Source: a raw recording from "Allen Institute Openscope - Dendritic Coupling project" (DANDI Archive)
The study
Awake head-fixed mice, free to run on a wheel, watch Gabor-patch sequences or natural movies while a dual-beam two-photon mesoscope records two depths of a visual area at once. The project asks whether coupling between apical dendrites and cell bodies depends on how well visual input matches predictions.

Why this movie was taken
It is one recording of many, not chosen for what it shows, with movies in their habitual forward direction. Male mouse 660986 (Rbp4-Cre;Camk2a-tTA;Ai93, 79 days), anteromedial visual area; GCaMP6f in layer 5 pyramidal neurons brightens when calcium rises. Left: nominal 22 µm, aimed at apical dendrites. Right: nominal 365 µm, aimed at cell bodies. Bright cells can ghost between panels. Contrast is fixed but separate per panel (gamma 0.7). Authors motion-corrected and denoised the data; three raw frames (11.2 Hz) are averaged per frame, about 0.27 s apart, which blurs fast events. Excerpt of 42.55 s; scale not recorded. Movies: 'flower' 0.8-9.8 s, 'worms' 10.8-19.8 s, 'Touch of Evil' 20.8-29.8 s, 'worms' 30.8-39.8 s, 'Touch of Evil' from 40.8 s; 1 s blanks between. The mouse runs throughout (2.1 s means 16-40 cm/s).

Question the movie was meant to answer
Does calcium signal change in either plane during habitual movies, blanks or running, and do the planes change together?

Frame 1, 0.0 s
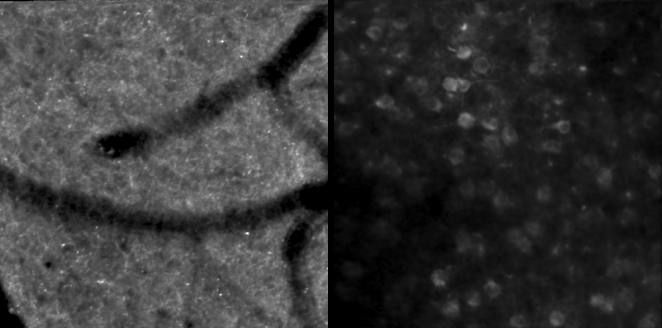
Layer 5 pyramidal neurons of the anteromedial visual area are seen here at two levels, while the mouse runs just before the first movie. Each cell body sits deep and sends an apical dendrite up to a tuft near the brain surface. Basal and perisomatic inputs drive the soma, whereas the tuft receives much long-range and feedback input. In other work, spikes travelling back up the dendrite and local dendritic calcium spikes link the two compartments; running can also alter visual responses. The experiment asks whether calcium in either plane follows familiar movies, blanks or running, and whether the planes change together.

In the superficial plane, GCaMP6f fills a dense felt of fine processes, probably mostly tufts, with scattered bright points that may be small dendritic cross-sections or boutons. Blood vessels cut through it as dark, unlabelled channels. In the deep plane, separate somata appear, several as rings around nuclei that largely exclude the indicator, and a few extend thin processes. A handful outshine their neighbours, but one frame cannot separate high calcium from strong expression or better focus. The state is therefore a baseline: no transient can be claimed yet, and no tuft can be assigned to a soma.

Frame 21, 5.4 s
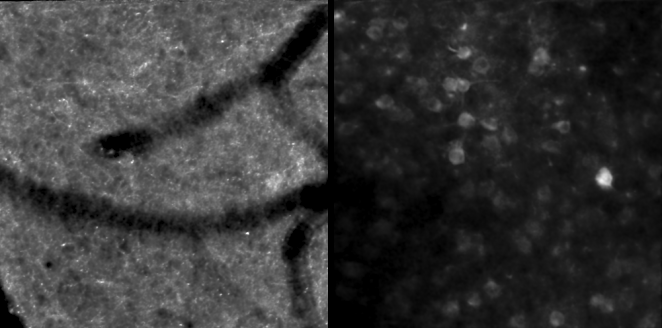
Individual layer 5 neurons fire in brief, staggered episodes during the flower movie, beginning just after it appears. Neither plane changes much before onset; one cell of an adjacent pair is then rising at 1.1 s and intense by 1.3 s, its partner follows by 1.6 s, and short dendritic segments light in the same interval. This fits a visual onset response, although one transition cannot exclude coincidence. The pair is much dimmer by 2.7 s, when a nearby ring-shaped soma is intense. Three others are bright at 4.5 s, and the latest starter, which peaks near 5.1 s, alone stays strongly bright at 5.4 s. GCaMP6f probably reports short spike bursts here. A lower soma that stood out at the start fades, so its earlier brightness was at least partly calcium.

In the superficial plane, separate branched dendrites light up at 2.1-2.7, 3.5-4.0 and 4.5 s, then largely fade, as back-propagating spikes or local dendritic spikes could produce. The branched one at 2.4 s lies close to the ring-shaped soma, but a short deep process nearby brightens with it too, and either could be its partner. A branch beside the vessel's blind end flares with a round soma below the pair at 3.7-4.0 s. Shared timing alone does not link a branch to a soma. The rounded superficial patches match active somata in position and are probably ghosts. With running continuous, its contribution cannot be judged.

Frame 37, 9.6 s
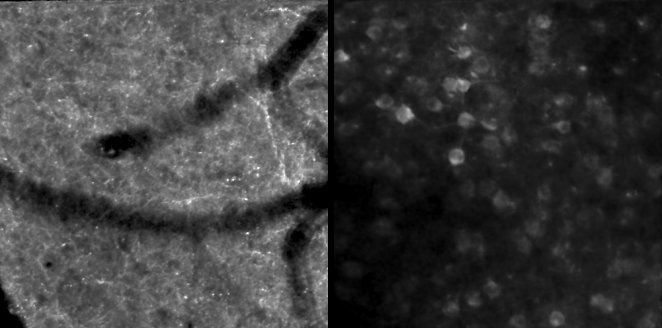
Layer 5 firing passes through a changing subset of neurons, and both planes move from a cluster of events into a shared lull and back, all within the flower movie. The soma bright at 5.4 s has mostly dimmed by 6.2 s, when one of the adjacent pair flares again along with its processes. The round soma below the pair fires again, peaking at 7.2 s, falls to about a quarter by 8.6 s, and bursts once more at 9.1 s; others brighten at 8.6 and 9.6 s.

Superficially, different dendrites light up at 5.9-6.2, 6.7 and 7.2 s, each set along extended branches. Calcium therefore probably rises through sizeable parts of particular tufts, by back-propagating spikes or dendritic spikes. A branch beside the vessel's blind end brightened with the round soma at 4.0 s and does so again at 7.2 and 9.1 s, making this a strong soma-tuft candidate although no trunk is visible. The branched dendrite of 2.4 s relights at 6.7-7.0 s together with the short deep process while the ring-shaped soma stays dim, so that process is its likelier partner.

Few branches stand out at 8.3-8.8 s, then a long dendrite beside the vessel fork lights at 9.6 s. Many tufts probably belong to somata outside the deep plane. Running and movie both persist through the lull, so neither alone sets this timing.

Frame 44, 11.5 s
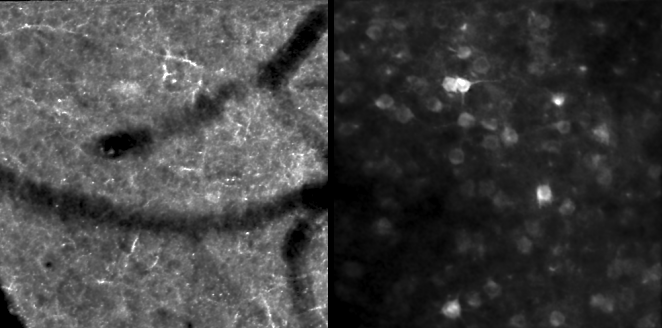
Layer 5 activity thins after the flower movie ends, then several neurons and dendrites become active in quick succession around the start of 'worms'. The long dendrite by the vessel fork fades by 10.2 s, and few branches stand out in the blank, although two neighbouring somata are bright, one of them rising to its peak at 10.2 s with no movie on screen. Running continues, so it does not by itself keep tufts active.

From 10.4 s, still within the blank, a lower soma and its processes brighten together with dendritic segments spread over that soma, and by 10.7 s both are intense. The segments fade sooner than the soma. This makes them a good tuft-soma candidate, probably coupled by a back-propagating burst, with or without a dendritic spike, though no connecting trunk is visible. The burst cannot be a response to 'worms', because it began before onset.

At 11.2 s, the adjacent pair fires again as branches light nearby; by 11.5 s, more somata and scattered dendrites have joined. Both pair members also fired within about 0.8 s of the flower onset, so this wave strengthens the case for a visual onset response, although one member fired mid-flower as well.

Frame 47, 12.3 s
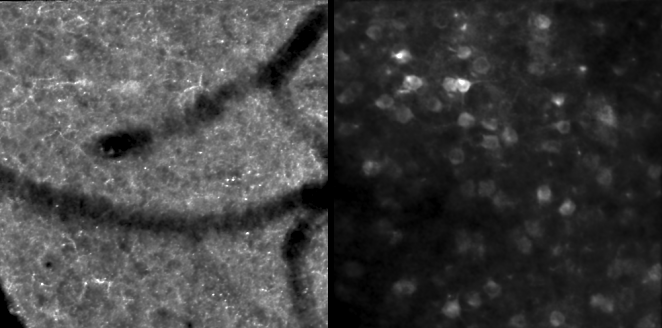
Firing in layer 5 passes to new neurons during the first 1.5 s of 'worms' while the earlier responders decay. The adjacent pair dims gradually, as does the bright soma below it, whose neighbour is brighter by 11.8 s. A soma on the far side of the pair also rises at 11.8 s and peaks around 12.0 s; another beside it follows at 12.3 s, after a short process next to it brightened at 12.0 s. This staggering suggests that any onset response is spread in time, or that ongoing activity is mixed with it.

Dendritic events turn over faster. Branches below the vessel fork and in a lower corner light at 11.8 s and fade by 12.0 s, when a long horizontal dendrite brightens roughly above the two newly active somata. That overlap makes a coupling candidate, but no trunk is visible. By 12.3 s most tufts are quieter while several somata stay raised, probably partly because somatic calcium signals clear more slowly, or because spiking continues there.

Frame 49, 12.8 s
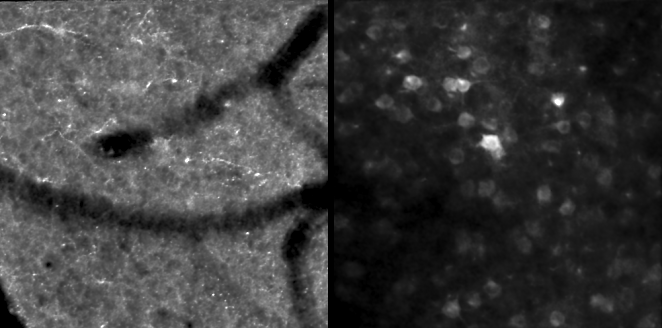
Two layer 5 neurons burst about two seconds into 'worms', too late for a simple onset response. A stellate-looking soma below the adjacent pair, dim at 12.3 s, brightens steeply at 12.6 s and further at 12.8 s, probably reporting a strong spike burst. A patch against its lower side rises a frame later and could be a basal dendrite or an overlapping, slightly defocused neighbour. A smaller soma toward the vessel-fork side jumps at 12.8 s; it had already fired in the onset wave at 11.2-11.5 s and was decaying, so this is its second burst. Meanwhile the pair and most other early responders keep decaying.

The dendritic plane is only weakly active at 12.6 s, so the first soma's initial rise has no conspicuous tuft counterpart in view. At 12.8 s several separate dendrites light together: a long one far from both somata, a short segment beside the vessel, and a thin one near the two somata. That last one could belong to either, with the tuft joining late through continued bursting or a dendritic spike; the small patch directly over the first soma is probably a ghost.

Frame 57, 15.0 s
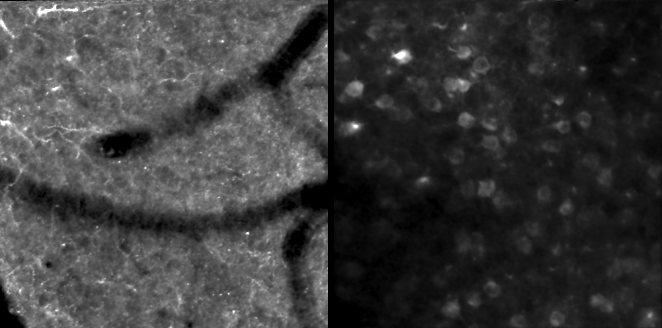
Layer 5 activity dips in the dendritic plane, then recruits new tufts and somata about three to four seconds into 'worms', with no movie transition to trigger it. The stellate soma has largely decayed by 13.6 s, so its burst was brief. Another soma, farther from the pair, is bright by 13.1 s and fades over the next second.

Superficially, a branched dendrite beside the vessel's blind end and a long one toward its fork ignite at 13.9 s, stay bright at 14.2 s and then fade. A compact, streak-like deep spot follows nearly the same course; it could be an apical trunk passing through the plane from a deeper soma, making it a coupling candidate, but continuity is not visible.

By 14.7 s three somata brighten in one neighbourhood as dendrites above that region flare intensely. Some of those dendrites were already active at 14.2 s, before the clear somatic rise. Shared drive could align the planes locally without these being the same cells; the rounded superficial patch over the brightest soma is probably a ghost.

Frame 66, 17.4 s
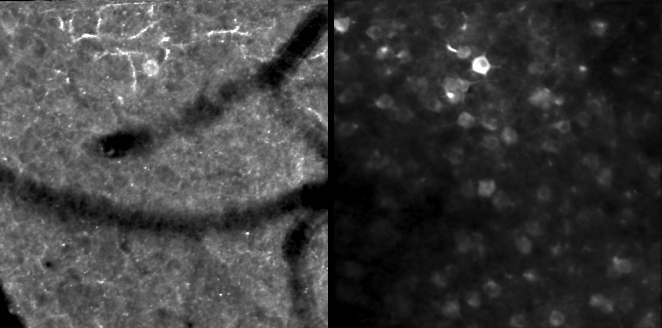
Layer 5 dendrites and somata now peak at different moments, about five to seven seconds into 'worms'. At 15.3-15.5 s, many branches light across the superficial plane as the previous somata decay and only one strongly brightened soma joins. The branch beside the blind end and its streak-like deep spot rise together for a second time, which supports that pairing. Shared input probably recruits many tufts here, mostly of cells outside the deep view. Two further somata peak around 15.8-16.1 s while the dendrites fall quiet.

A ring-shaped soma near the adjacent pair, the one that fired at 2.4 s, then rises at 16.1 s and is intense by 16.6 s, its nucleus still dark, probably reporting a strong spike burst. Apart from its rounded ghost, few superficial branches stand out. Branches over that region appear only at 16.9 s and flare at 17.1 s, spreading to others by 17.4 s. They are the branches that lit at 2.4 and 7.0 s, and now as then the short deep process nearby flares with them, while the ring-shaped soma barely changes. Because the soma was silent at 7.0 s and now fires about 0.8 s ahead of them, the process, probably another cell's dendrite, is the better partner.

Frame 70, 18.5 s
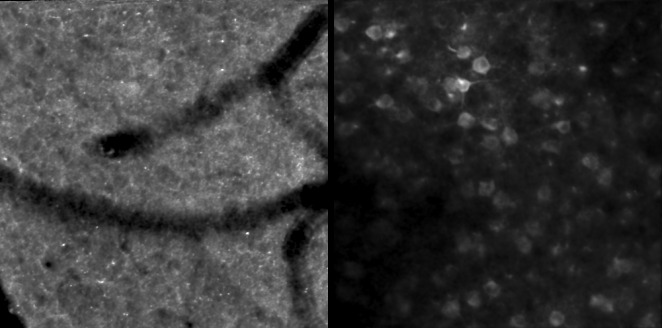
Tuft activity collapses in layer 5 while somatic firing moves to other cells, about seven to eight seconds into 'worms'. Most of the dendrites that had just flared stay bright at 17.7 s and are nearly dark by 17.9 s, but one descending branch has already faded at 17.7 s. That branch may belong to another cell, or may clear its calcium sooner. The short deep process also fades by 17.9 s, whereas the ring-shaped soma declines gradually through 18.5 s. Thin processes generally clear calcium faster than somata, so this decay alone would not separate them; the shared rises at 2.4, 7.0 and 17.1 s are the stronger reason to pair the process with these dendrites.

At 17.9 s a soma beside the ring-shaped cell, probably one of the adjacent pair, brightens with a thin process and stays raised, as do two somata near the upper edge. Superficially, only a few short segments brighten then, and the diffuse patch over the first soma is probably its ghost. Strong tuft calcium thus need not accompany visible somatic activity, although these cells' tufts may lie outside the superficial view. In other layer 5 neurons of visual cortex, about 40% of somatic calcium events faded before reaching the apical tuft [PMC6974354].

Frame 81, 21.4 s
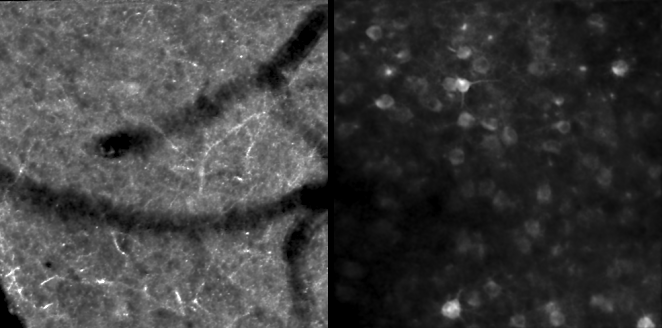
Layer 5 somata keep firing into the blank after 'worms' while most tufts are quiet, then many tufts become active together after 'Touch of Evil' begins. At 19.0 s a cluster of somata flares with branched dendrites over the same neighbourhood. The dendrites have nearly faded by 19.5 s while two somata stay bright, which makes a coupling candidate, although some of the superficial patches are probably ghosts.

One of the adjacent pair, the round soma below it and another soma brighten at 19.8-20.1 s, and one more by 20.3 s, within the blank. Some of this firing therefore does not need a movie on screen. The last two were also bright around the end of the flower movie, so a response to movie offset, or activity begun late in the clip, remains possible. The branch beside the blind end faintly lights with the round soma, as at 4.0, 7.2 and 9.1 s; otherwise few branches accompany this firing.

At 20.9 s tufts are still quiet. By 21.4 s dendrites light below the vessel fork and toward the lower corner, and somata elsewhere brighten. The lower soma that burst at 10.7 s is among them, but its candidate segments rise only to about a third of their earlier level, as if this burst reached the tuft weakly. This wave follows a movie start, as did those at 1.3 and 11.2-11.5 s, but similar waves also arose mid-movie.

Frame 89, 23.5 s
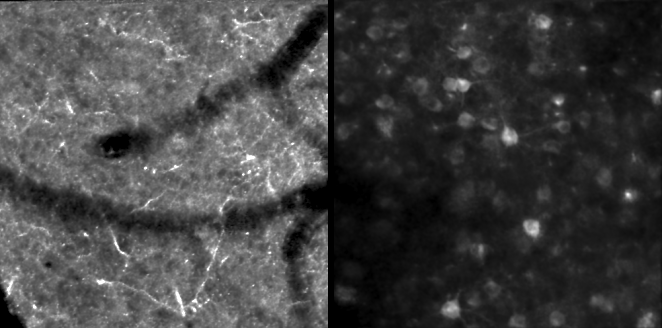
Layer 5 tufts run through two waves early in 'Touch of Evil', while somatic firing partly bridges the gap between them. One of the adjacent pair, quiet since the first seconds of 'worms', jumps at 21.7 s as its still-bright partner refires; both peak around 21.9-22.2 s, with a thin process lit, probably reporting strong bursts. The first cell has now risen within a second of all three movie starts, flower included, so it probably responds to onset rather than to one clip. By 22.7-23.0 s the tufts are nearly quiet although the pair is still raised, partly because somatic calcium clears slowly. Over the pair, the superficial plane shows mainly rounded ghosts, so its bursts again lack a clear tuft partner. A soma beside it brightens during this lull.

By 23.3-23.5 s, tufts flare across much of the plane as two other somata brighten. Several lower dendrites that were active at 21.4 s and had faded light again, so particular branches are re-recruited within about two seconds of the same clip. A long dendrite crossing the lower vessel rises with the soma just beside its position, making a coupling candidate, though no trunk is visible. This second wave comes about 2.5 s after onset, so changing movie content or internal drive could explain it.

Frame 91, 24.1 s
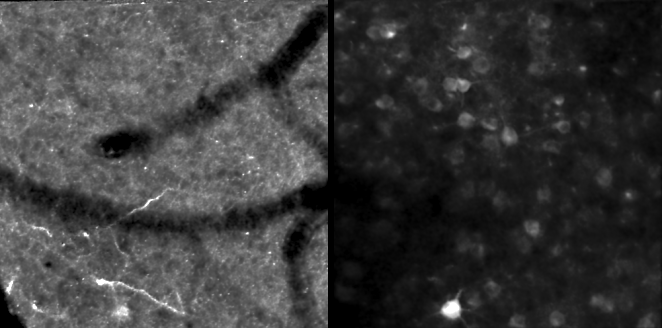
One layer 5 neuron repeats its earlier soma-tuft match as the wider dendritic wave collapses about three seconds into 'Touch of Evil'. The lower soma that burst at 10.7 s climbs from 23.5 to 24.1 s and lights several of its own processes, which suggests a prolonged burst. Most dendrites elsewhere fade by 23.8 s, yet a long branch passing over that soma, another crossing the lower vessel and segments toward the corner strengthen or persist. These are the same branches that accompanied its burst at 10.7 s, so with the round soma and its blind-end branch this is one of the two best candidates. Continued back-propagating spikes, perhaps with dendritic spikes, could sustain them, and their selective survival argues against purely plane-wide drive. The weaker burst at 21.4 s lit them only faintly, as if tuft invasion grows with burst strength. No trunk is visible, and the rounded patch among them is probably the soma's ghost.

The earlier candidate dendrite beside the other soma is nearly gone by 23.8 s, while that soma dims more slowly, consistent with coupling but not proof. A soma near the upper edge brightens at 24.1 s with no conspicuous dendrite above it, so the planes still match only for some cells.

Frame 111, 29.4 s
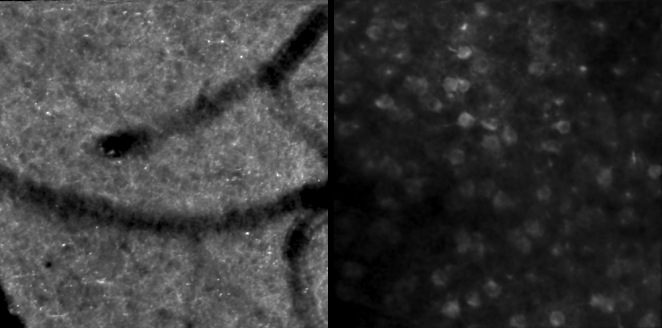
Layer 5 activity becomes sparse after the dendritic wave, with cells and tufts firing in mostly separate episodes through the rest of 'Touch of Evil'. By 24.9 s the candidate branches over the lower soma have nearly faded while the soma is still bright. This fits the end of a shared burst with slower somatic clearance, but does not prove the link. A long dendrite below the vessel fork is bright then, without a strong new somatic partner.

At 26.0 s a soma below the adjacent pair fires strongly enough to fill several proximal processes. This is the stellate cell's neighbour, which also fired at 16.1 and 23.5 s; the stellate cell itself stays dim. Over it the superficial plane shows mainly a probable ghost, so its tuft may lie elsewhere or stay uninvaded. Other somata follow at 26.8 and 27.0-27.6 s, the latter alongside short dendrites toward the lower corner, and a small dendritic cluster lights beside the vessel's blind end at 27.8 s.

At 28.6 s scattered tufts light while only one soma, near the upper edge, clearly brightens; the tufts then quieten by 29.4 s, before the movie ends. Dendritic and somatic activity thus remain only partly coupled, with running and movie continuing through both flare and lull.

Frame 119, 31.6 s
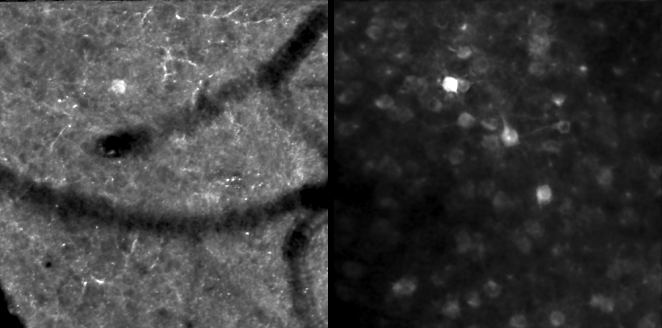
Layer 5 neurons stay quiet through nearly the whole blank, then somata and tufts switch on together at the start of 'worms'. Until 30.8 s only a short dendrite near the vessel fork's side branch brightens, so continued running again fails to sustain activity. By 31.3 s, at most half a second into the movie, one of the adjacent pair and a lower soma are intense, probably reporting strong bursts. The pair's other member barely changes, so the two can fire independently.

Branched dendrites near the vessel light in the same interval, fitting shared visual drive to both compartments. Many are the branches that lit 0.7 s into the first 'worms'. The intense pair cell has now risen within a second of all four movie starts, whichever clip followed, which points to a response to onset itself; the lower soma fired after three of them but not after flower, so clip content probably matters for some cells.

By 31.6 s several of those branches dim, while dendrites near the upper edge and lower corner strengthen. A pear-shaped soma, the one that fired at 26.0 s, keeps rising along with the process leaving it, perhaps its proximal apical dendrite, but no tuft can be assigned to it. The rounded superficial patch matches the pair cell's position and is probably its ghost.

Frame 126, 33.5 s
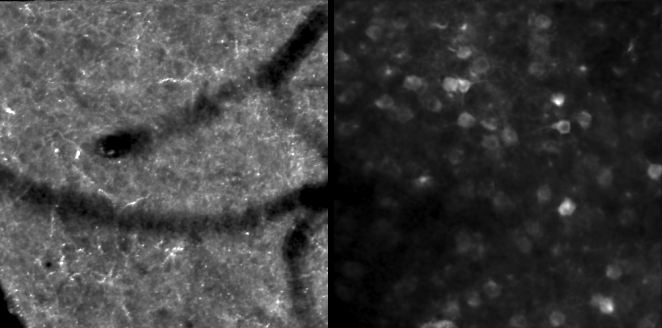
Layer 5 activity passes from the onset responders to a sequence of other cells, and tufts switch on twice more within the first three seconds of 'worms'. The earlier dendrites are nearly dark by 31.8 s, while the intense pair cell and the pear-shaped soma decline more slowly. The pair's second member brightens only at 32.6-32.9 s, more than a second after its partner's burst, although the partner also rises slightly again; the two therefore share only part of their drive.

A soma on the far side of the pair flares at 32.1 s, one toward the vessel fork peaks near 32.9 s, and a lower one brightens from 33.2 s. The same three fired in the same order in the first 'worms', with strong bursts at about 1.8, 2.3 and 2.6 s into the clip then and 1.6, 2.1 and 2.9 s now, so the clip probably drives this sequence. Thin superficial processes over the first soma make a coupling candidate, although the rounded patch there is probably its ghost. By 32.6 s, long dendrites light across the upper region and beside the vessel's blind end, then fade. A compact deep spot above the pair has a similarly brief course, slightly delayed, and could be a passing apical trunk.

At 33.5 s, tufts below the lower vessel ignite as more lower somata brighten, with no transition; changing movie content or internal drive probably recruits them.

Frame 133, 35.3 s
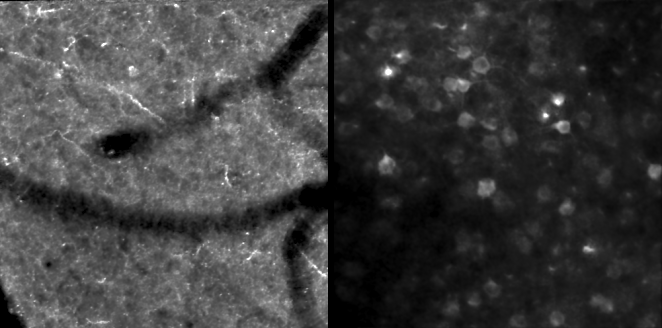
Layer 5 tufts fall silent while one soma carries an intense burst, then tufts and deep cells become active together about 4.5 s into 'worms'. The lower tufts fade by 34.0 s. A soma with radiating processes jumps at 33.7 s, saturates around 34.0-34.3 s and then declines, probably reporting sustained high-frequency spiking that filled its proximal dendrites. It stayed quiet at this point of the first 'worms', so this burst is not locked to the clip. The superficial patch at its position is mainly a ghost. Dendrites near the vessel fork light at its start but fade sooner, making them only weak candidates for its tuft.

A compact spot above the adjacent pair peaks at 34.0 s and is nearly gone by 34.8 s, fast like a dendrite and possibly a passing trunk. The ring-shaped soma beside it brightens only afterward.

At 35.3 s, long upper dendrites flare with new somata and several compact deep spots, one already faint at 35.1 s. Tufts also flared 4.7 s into the first 'worms', but the branches lit now overlap little with that set and somewhat better with those of 14.4-14.7 s. Clip content may therefore recruit some tufts here, with timing that shifts by up to a second between showings.

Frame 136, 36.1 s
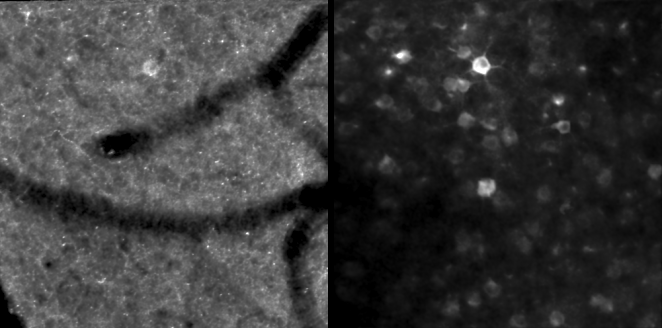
The ring-shaped layer 5 neuron near the adjacent pair fires strongly again about 5.3 s into 'worms', matching when this soma rose during the first showing. Its calcium creeps up slightly from 35.3 s, then by 36.1 s fills the cytoplasm around the dark nucleus and several proximal dendrites, probably reporting a high-frequency spike burst. Another soma below it also reaches its peak near 36.1 s, as it did 5.3 s into the first showing. Together these strengthen the case for drive locked to clip content, although two showings remain few.

The long upper dendrites dim by 35.6 s and are nearly gone by 35.9 s, when a branched dendrite beside the vessel's blind end is still bright. It is the branch that flared at 13.9-15.8 s in the first 'worms'. The streak-like deep spot that accompanied it then now stays dim, which weakens that trunk candidate; a deep soma some distance away rises a frame before the branch but outlasts it little, so that pairing is weak too. The compact deep spots also fade, consistent with passing trunks. Apart from a rounded ghost, the ring-shaped cell's burst has no visible tuft counterpart, and the branches of 2.4, 7.0 and 17.1 s stay dark, as expected if they belong to another cell.

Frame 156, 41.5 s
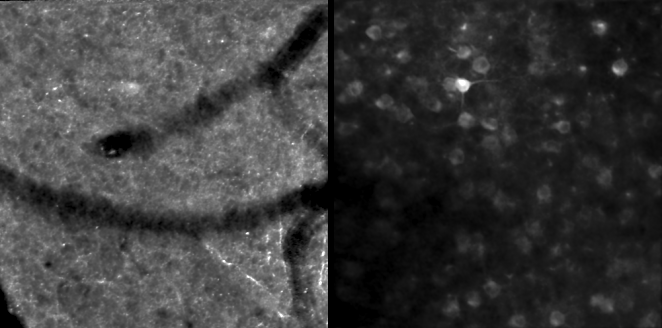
Layer 5 somata fire in turn through late 'worms' and the blank, with two brief tuft waves among them, then dendrites ignite early in 'Touch of Evil'. At 37.2 s dendrites light across the upper region as the ring-shaped cell fires a renewed burst that keeps it bright to 38.3 s. The pattern resembles the wave 6.6 s into the first 'worms', and a soma at the edge peaks about 6.3 s into both showings.

At 38.8 s one of the adjacent pair brightens with two processes. It is intense from 39.1 s through 40.7 s, probably reporting repeated bursts into the blank; the superficial patch over it is mainly a ghost. An upper soma flares at 38.8 s with branched dendrites over it, which have faded by 39.6 s while it stays bright, and it repeats its soma-dendrite flare of 19.0 s. At 39.9 s, just after the movie ends, the round soma below the pair bursts with its blind-end branch, the fifth such match. The same soma fired at this phase of the first 'worms', so late-clip content or movie offset could drive it.

By 41.5 s long dendrites below the lower vessel light, about 0.7 s after onset. They are not those of the first 'Touch of Evil' start but match branches lit at 15.5-15.8 s in 'worms', so they do not show a clip-specific response, and no clear somatic partner lies below them.

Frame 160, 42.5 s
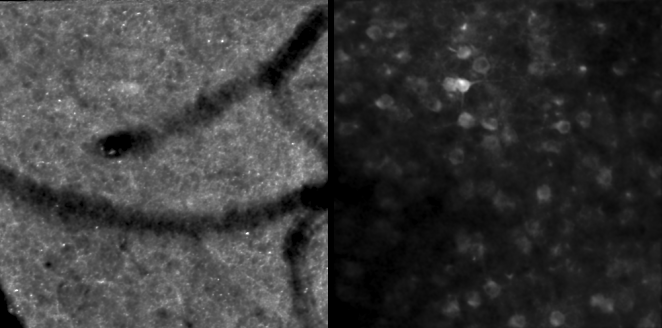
Layer 5 tufts and somata respond together again about 0.9 s into 'Touch of Evil', then the tufts fall silent first. At 41.7 s the pair's dimmer member jumps to match its bright partner, two other somata farther down rise, and a fourth brightens at the lower edge. The lower-corner dendrites are still lit then, joined by branches near the upper edge and below the vessel's blind end. By 42.0 s nearly all these dendrites have dimmed, while the pair clears slowly through 42.5 s, probably because somatic calcium outlasts brief bursts.

The jumping pair cell has now risen within a second of all five movie starts, so it probably reports onset rather than this clip. The lower-edge soma rose strongly only after the two 'Touch of Evil' starts, which suggests that other cells add clip-specific responses. The rounded superficial patch swells with the pair, as a ghost would.

Over the excerpt, both planes changed during movies and somata also fired in some blanks. The planes rose and fell together in total activity, although individual bursts and branches often did not match. Because the mouse never stopped running, locomotion's contribution cannot be separated.

